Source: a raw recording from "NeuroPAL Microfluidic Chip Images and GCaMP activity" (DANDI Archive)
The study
Young adult C. elegans of a NeuroPAL strain, whose colour code lets neurons be identified in a separate still image, are held in a microfluidic chip. Their head neurons are imaged while two odours and a salt are presented in turn, in an order that differs between worms. The collection was made to ask how activity across identified neurons represents chemical stimuli.

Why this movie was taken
It is one worm of many (20191030_07, strain OH16230), not chosen for what it shows. GCaMP6s is in all neuronal nuclei: round grey spots that brighten as calcium rises. 10 s pulses: 2-butanone 19.8-29.8 s, 160 mM NaCl 79.8-89.8 s, 2,3-pentanedione 139.8-149.8 s. One panel, spinning-disk confocal, 4 volumes a second, 3 averaged per frame (about 0.75 s); 240 frames, 0-179.2 s, excerpted from a longer recording. Maximum projection of 21 planes 1.5 µm apart, so nuclei at different depths can overlap; enlarged 2x; 0.267 µm pixels. Fixed contrast, gamma 0.7; motion and bleaching uncorrected; view may be rotated or mirrored. No neuron is labelled; fine specks behind the brain are probably gut autofluorescence.

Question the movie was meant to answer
Does the brightness of any head nuclei change around each pulse, which ones, when, and does it differ between stimuli?

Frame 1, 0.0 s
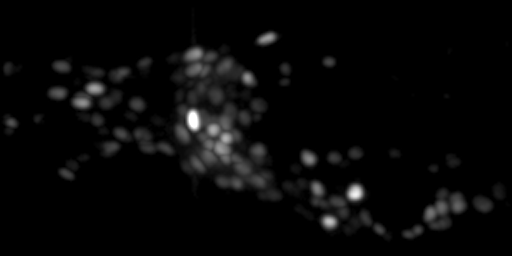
The head nervous system of a young adult worm lies here without added odour or salt, about 20 s before the first pulse. The nose is probably at the sparse end, where scattered nuclei fit the anterior ganglion. The crowded middle would be the ganglia around and behind the nerve ring, the ring of processes where most head synapses form. The trail of nuclei leading away along one edge is probably the retrovesicular ganglion and start of the ventral cord.

In worms generally, paired amphid sensory neurons sample chemicals through openings at the nose. They signal to interneurons, which drive command and motor neurons for forward movement, reversal and turning. Some sensory cells fire when a stimulus arrives, others when it leaves. Depolarization lets calcium in, and nuclear GCaMP6s reports it with a lag of a second or so. Two odours and salt therefore test whether different cells respond to each.

Activity already looks uneven: one nucleus in the crowded ganglia saturates, two in the ventral group are strong, and most are dim. Those bright cells may hold high calcium, consistent with ongoing motor-circuit activity, but a single frame cannot separate this from stronger reporter expression. Only change over time will.

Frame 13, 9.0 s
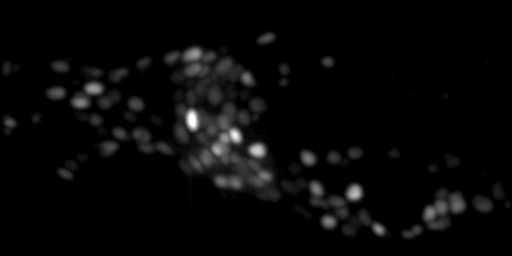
The brain switches state on its own, about 10 s before any odour arrives. Activity holds nearly steady until 6 s. Then, within about 3 s, two nuclei at the rear of the crowded ganglia go from dim to among the brightest. Smaller rises follow in the ventral part of the same ganglia, in one nucleus at the front of the opposite edge, and in one cell along the ventral cord. At the same time a central nucleus that had been bright fades to near background, and the strong ventral cell dims.

Opposite, near-simultaneous changes in separate ganglia suggest linked cells rather than drift or bleaching. In other immobilized worms, reversal command neurons such as AVA, with their partners, switch on as forward-promoting cells fall silent. This is probably such a motor-command transition, though no cell is identified here. Spontaneous switches like this mean that a rise during a pulse is not by itself evidence of sensing.

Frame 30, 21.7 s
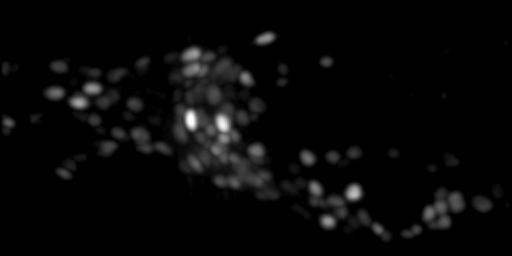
The brain leaves the reversal-like state just as the first odour arrives, and one neuron responds on top of that switch. From 9 s to about 16 s the two rear nuclei stay high, while the brightest cell at the front of the crowded ganglia slowly dims. The ventral-cord cell peaks near 11 s, fades, and rises again by 19 s. The exit begins before butanone: one rear nucleus declines from about 16.5 s, a small neighbour brightens from about 17 s, and by 19.5 s both rear nuclei are falling and the front cell is recovering. By 21.7 s the rear nuclei are low, the front cell is near saturation, and the lone dorsal nucleus, an anterior cell and two ventral cells are rising. This swap was under way about 3 s before the odour, so butanone did not start it, though it could have hastened it.

A central nucleus just in front of the rear pair behaves differently. It lies behind the central cell that faded earlier, and it stayed flat through the first switch. It starts to rise within about 1 s of butanone onset and is near its peak by 21.7 s. It probably senses the odour or receives input from a cell that does; two overlapping nuclei are possible.

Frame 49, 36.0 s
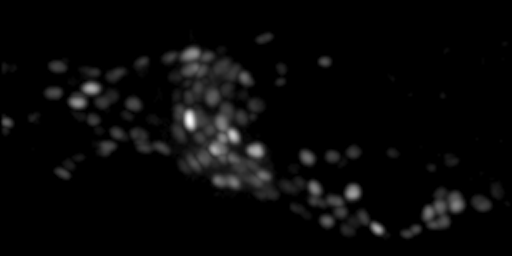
The brain holds its opposing, forward-like state through the butanone pulse. Two neurons then respond to odour removal at 29.8 s, and the reversal-like state follows within about 4 s. Until 31.5 s the front cell stays saturated, the strong ventral cell is bright, and both rear nuclei stay low. By 33.7 s both rear nuclei have jumped up, a neighbouring ventral nucleus rises, and the ventral-cord cell follows, still climbing at 36 s. The front and ventral cells dim together, repeating the earlier pairing and strengthening the linked-command reading.

The central nucleus that flared at butanone onset loses more than half of that rise by 30 s, then brightens again to a second, smaller peak near 32 s. One nucleus in the dorsal half of the crowded ganglia edges up during the pulse, rises sharply from 30 s, peaks near 32-33 s and is falling by 36 s. Both start 1-2 s before the rear pair, so they could report odour removal and help trigger the switch. In other worms, AWC neurons fire when attractive odour leaves, and one of the pair is needed for butanone attraction (PMC12324235), so the dorsal-half cell could be AWC or a follower. One pulse cannot exclude another spontaneous switch. The lone dorsal nucleus fades, recovers briefly and fades again, so it does not simply track the odour.

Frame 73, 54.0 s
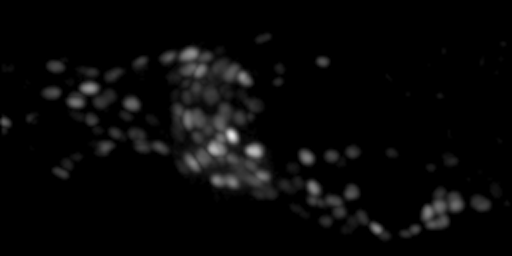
The brain stays in the reversal-like state for the whole interval, with no stimulus present, so its circuits can sustain that state after any odour-removal trigger has passed. Both rear nuclei stay high and one brightens further by 51-54 s. The opposing front cell, still near saturation at 36 s, loses most of its signal by about 45 s and then fades slowly, while the strong ventral cell dims by 42 s. This decline is slower than the rear cells' jump, probably reflecting calcium clearance and slow reporter decay.

Output cells vary within the steady state. One nucleus in the far ventral-cord cluster flares abruptly at about 36.7 s, 7 s after odour removal, peaks near 38 s and is back down by 45 s. The ventral-cord cell dims by 42 s, recovers at 48-51 s and dims again, possibly motor activity riding on a constant command.

The dorsal-half nucleus that rose around odour removal is near baseline by about 38 s and the central nucleus by about 41 s, while the reversal-like state continues. Their activity is therefore brief and separate from the state, as expected of odour-off signals, but needs repetition.

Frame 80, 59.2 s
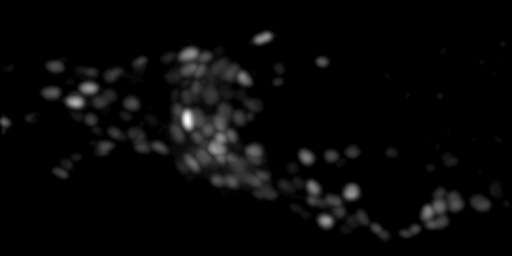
The brain leaves the reversal-like state with no stimulus present, about 28 s after butanone ended and 20 s before salt. The exit takes about 3 s. A small neighbour of the rear pair starts to brighten from about 56 s. Both rear nuclei then decline together from about 57 s, one leading the other by less than a second, and are low by 59.2 s. The front cell begins to climb at the same time and is near saturation by 59.2 s, as the lone dorsal nucleus, an anterior cell and two ventral cells rise. The ventral-cord cell and another anterior cell dim.

Release from inhibition as the reversal-like cells weaken could link these changes, but they overlap too closely for the slow reporter to show which leads.

The same group rose around butanone onset, so its rise then, including the dorsal cell's, is better explained by the switch than by direct odour drive. The central nucleus that flared with butanone is the exception: it stays flat through this exit, which strengthens its link to the odour. Forward-promoting neurons such as RID, or neurons for the turn that often ends a reversal, are plausible members of the state group, but identities remain a guess.

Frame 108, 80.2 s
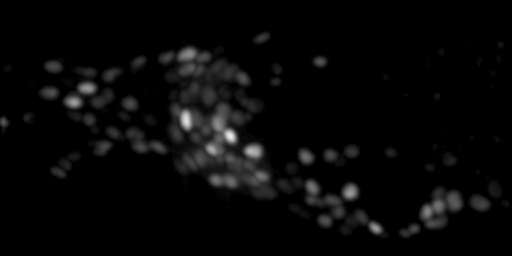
The brain holds its forward-like state for about 17 s without added odour or salt, then switches to the reversal-like state about 2 s before salt is due. By 63 s the front cell and strong ventral cell are saturated, the second ventral cell is bright and the more anterior of the two central nuclei has risen, while both rear nuclei are low. The lone dorsal nucleus dims and recovers repeatedly within this state, peaking near 70 and 76 s, so its activity is probably gated by the state, with a faster drive on top.

From about 77 s both rear nuclei jump up, and they are past halfway by 78.7 s, with a nearby ventral nucleus, a cell at the front of the opposite edge and the ventral-cord cell following. The front, anterior central, dorsal and strong ventral cells dim.

Salt starts at 79.8 s, so this switch was spontaneous unless delivery was early. The central nucleus that followed butanone does not join it: it is still flat at 79.5 s and only begins to rise at 80.2 s, after salt onset. Any salt response must be read against the switch, but the two start about 3 s apart.

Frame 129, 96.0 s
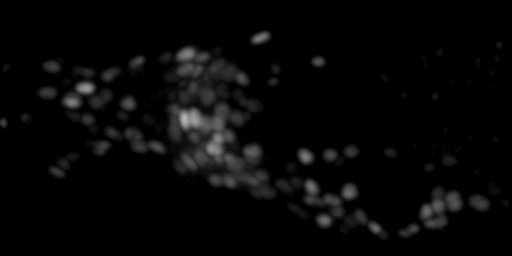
Salt onset recruits two neurons that the state switch alone does not explain. The central nucleus in front of the rear pair climbs from 80.2 s to near saturation by 81.7 s, then decays through the pulse. The dorsal-half nucleus rises from 81 s, holds a plateau until about 86 s, declines gently, and drops faster once salt leaves. Both are near baseline by 96 s. Neither moved at the uncued switches near 7 and 58 s, yet both rose after butanone removal and the central one also at butanone onset, so chemical change is the common factor. In other worms, ASEL is activated by rising NaCl (PMC6333676), and AWC-ON salt responses have been measured too (PMC4577979). Another worm in this collection has a nucleus that pairs butanone removal with salt, as the dorsal-half cell does here. Direct sensing cannot be separated from relay.

The reversal-like state persists beneath this response. Both rear nuclei stay high until about 91.5 s, then drop by 96 s, after salt leaves. The lone dorsal nucleus brightens by 93 s and the front cell recovers by 96 s, again with a small nucleus brightening beside the rear pair. A nucleus adjoining the front cell starts rising earlier, at about 90-91 s and before the rear pair falls. It could signal salt removal or help drive the exit.

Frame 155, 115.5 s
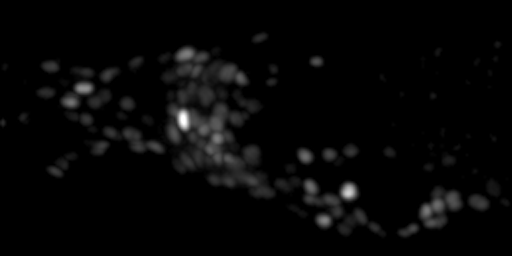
The brain completes its exit from the reversal-like state and then holds the forward-like state with no stimulus present. The front cell saturates by 99 s and stays bright, while the strong ventral cell climbs more slowly, nearing saturation by 102.7 s, then dims slightly. The rear pair and ventral-cord cell sink to low levels. This long hold again suggests that recurrent circuit activity maintains the state.

Within this steady state, the nucleus adjoining the front cell peaks near 97 s, fades continuously and is dim by about 112 s, so it does not maintain the state. It did not rise at the uncued exit near 58 s, which makes a slow response to salt removal likelier than a general exit signal. In other worms, the salt neuron ASER is activated when NaCl falls (PMC6333676), so it is one candidate, or this cell may follow such an input. The central nucleus that flared at salt onset stays at baseline throughout, as expected if it follows chemical change rather than state.

The lone dorsal nucleus dims by 102.7 s, flares at 108.7 s and dims again while the front cell stays nearly constant. This supports a faster drive within the state, perhaps tied to head-bending circuits.

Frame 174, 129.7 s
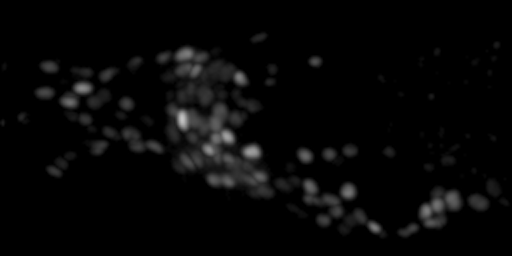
The brain re-enters the reversal-like state with no stimulus present, about 39 s after salt ended and 11 s before pentanedione. The forward-like state holds until about 125 s, although the strong ventral cell is already dimming slowly. The lone dorsal nucleus flares again at 120-123 s without disturbing the front cell.

From about 126 s a nucleus at the rear of the dorsal half brightens, and by 127.5 s the front cell begins to dim. By 129.7 s both rear nuclei, a nearby ventral nucleus, several cells along the ventral margin, the front cell of the opposite edge and the ventral-cord cell rise together, while both strong ventral cells drop.

Early weakening of forward-like cells could release the reversal group, but reporter lag blurs the order. The leading nucleus is not the dorsal-half cell that rose after butanone removal and with salt; that cell stays at baseline here, and so does the central nucleus that flared with butanone and salt. Entering the reversal-like state is therefore not enough to activate either, which makes their earlier responses more likely to be chemical.

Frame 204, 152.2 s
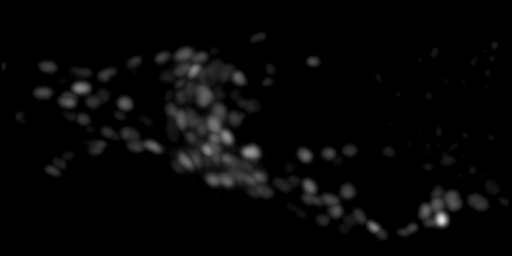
Pentanedione recruits a large nucleus in the dorsal half of the crowded ganglia. It is dim before the pulse, begins to rise at 140.2 s (within 1 s of onset), is bright at 144.7 and 148.5 s, and is clearly falling by 152.2 s, after the odour leaves. It is larger and sits slightly more dorsally than the salt-responsive nucleus that overlaps it in projection, so it is probably a different cell. The rear nuclei stay mostly high, so no switch of state accounts for it. A nucleus along the ventral margin ahead of the crowded ganglia follows the pulse too, stepping up by 142 s, holding, and falling within about 2 s of removal. Both could sense the odour or relay it.

A smaller nucleus farther dorsal dims from about 143 s but recovers from about 148 s, before the odour leaves, so it does not fit an odour-off cell. Removal is marked instead by the central nucleus seen with butanone and salt, which rises modestly by 152.2 s, and by a far ventral-cord nucleus, which starts to flare at about 150 s. A similar flare began at 36.7 s, also in this state after odour removal, so motor drive or odour-off input remain possible.

The reversal-like state otherwise persists: the front cell fades slowly to about 141 s and the ventral-cord cell peaks near 133 and 149 s.

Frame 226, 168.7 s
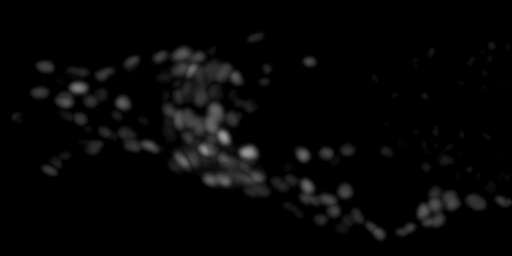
The brain stays in the reversal-like state for about 19 s after pentanedione leaves, while the transient responses inside it die away. Both rear nuclei remain high, and the one nearer the middle of the crowded ganglia brightens gradually to about 166 s. Already lasting about 40 s, this is the longest such episode so far. Odour could be prolonging it, but the spontaneous episodes vary too.

The large dorsal-half nucleus continues its fall and is dim by about 157 s. A rise just after onset and a loss within about 8 s of removal strengthen the link to pentanedione, although there is only one pulse. The central nucleus peaks near 152 s, a weaker rise than those after butanone or salt, and is back to baseline by about 158 s. It rose here without any switch, which supports a response to odour removal.

The far ventral-cord nucleus falls from its peak to its neighbours' level by about 160 s, as expected if one calcium burst ended and the reporter slowly cleared. The more anterior ventral-cord cell dims by about 166 s, while a cell still farther back brightens briefly near 158 and 168 s. Since the rear pair stays high, motor output probably varies beneath a steady command.

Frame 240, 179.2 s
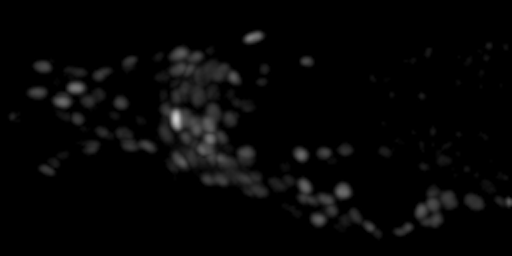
The brain leaves its longest reversal-like state, about 48 s after entering it and 27 s after pentanedione ended. Both rear nuclei hold until about 175.5 s, then fall by 177.7 s, the one nearer the middle slightly ahead, as a small nucleus beside them brightens. The front cell begins to rise only at about 177 s and is still climbing at 179.2 s, when the lone dorsal nucleus and two ventral cells also brighten and an anterior cell dims.

This repeats the exit seen near 58 s, and the small neighbour has now risen at all four exits. It may help end the reversal state or mark the turn that can follow in freely moving worms, although it was also bright during part of the second reversal-like episode. Loss of inhibition from the rear group could then release the forward-like cells, though reporter lag limits the timing.

With no stimulus change here, internal dynamics remain the simplest cause. The central nucleus that followed the chemicals stays flat. Across the movie, switching dominates, but that nucleus rose only after butanone onset, butanone removal, salt onset and pentanedione removal, and at no uncued switch. It and the pentanedione-timed dorsal cell are the best sensory candidates.

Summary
Head neurons in this worm divide into two opposing groups whose calcium alternates, probably the forward and reversal motor-command states known from other immobilized worms. In one, a front cell of the crowded ganglia, two ventral cells and intermittently a lone dorsal nucleus are bright (0.0, 179.2 s). In the other, two rear nuclei, nearby ventral neurons and a ventral-cord cell are bright (36.0, 80.2, 129.7 s). The reversal-like state ran from about 7 to 20 s, 33 to 58 s, 78 to 94 s and 129 to 177 s, with the forward-like state between. Several switches came with no stimulus change, and both states persisted without added odour or salt, so internal circuit dynamics probably sustain them. At exits the rear pair fell over 2-4 s as a small neighbour rose and the front cell climbed. Pulse-timed responses rode on these states. A central nucleus rose at four stimulus edges and at no uncued switch, a dorsal-half nucleus rose after butanone removal and with salt, and a larger nucleus overlapping it rose during pentanedione.

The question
Yes for a few nuclei; most others follow the state switches. The central nucleus in front of the rear pair began to rise within about 1 s of butanone onset and of salt onset, peaked again near 32 s after butanone removal, and rose weakly after pentanedione removal (152 s). It stayed flat when the state changed near 7, 58, 129 and 177 s. The dorsal-half nucleus peaked near 32-33 s after butanone removal and was high through the salt pulse. A larger, overlapping dorsal-half nucleus rose from 140.2 s, stayed bright at 144.7-148.5 s and fell after pentanedione left, within a steady state; a nucleus on the anterior ventral margin followed the same pulse. A nucleus adjoining the front cell rose from about 90 s, at salt removal. Responses therefore appear to differ between stimuli. The butanone exit began about 3 s before the odour and the salt-time switch about 2-3 s before the salt, so neither was started by its stimulus; the re-entry after butanone removal may be odour-off or coincidence. Each stimulus was given once, nuclei can overlap, and no neuron is identified.

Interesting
1. A small nucleus beside the rear pair brightened at all four reversal-like exits (about 18, 57, 95 and 177 s). It may help end that state or mark a turn, but it was also bright within the second reversal-like episode (37-50 s), so it is not specific to exits. I am fairly sure of the association, not of causation. Identify it by NeuroPAL, then silence or activate it optogenetically and measure state duration.

2. The lone dorsal nucleus flared repeatedly within the steady forward-like state (about 70, 108 and 121 s) while the front cell stayed nearly constant. This suggests a faster rhythm gated by the state, perhaps for head bending. Confidence is moderate for gating, low for function. Faster imaging in worms with free heads could test whether flares match bends.

3. A far ventral-cord nucleus began to flare at 36.7 s and 150 s, both in the reversal-like state, about 7 s and under 1 s after odour removal. Such different delays favour motor output over a fixed odour-off input, though either is possible. Confidence is low. Repeated odour pulses and buffer-only switches, sorted by state, would separate these.

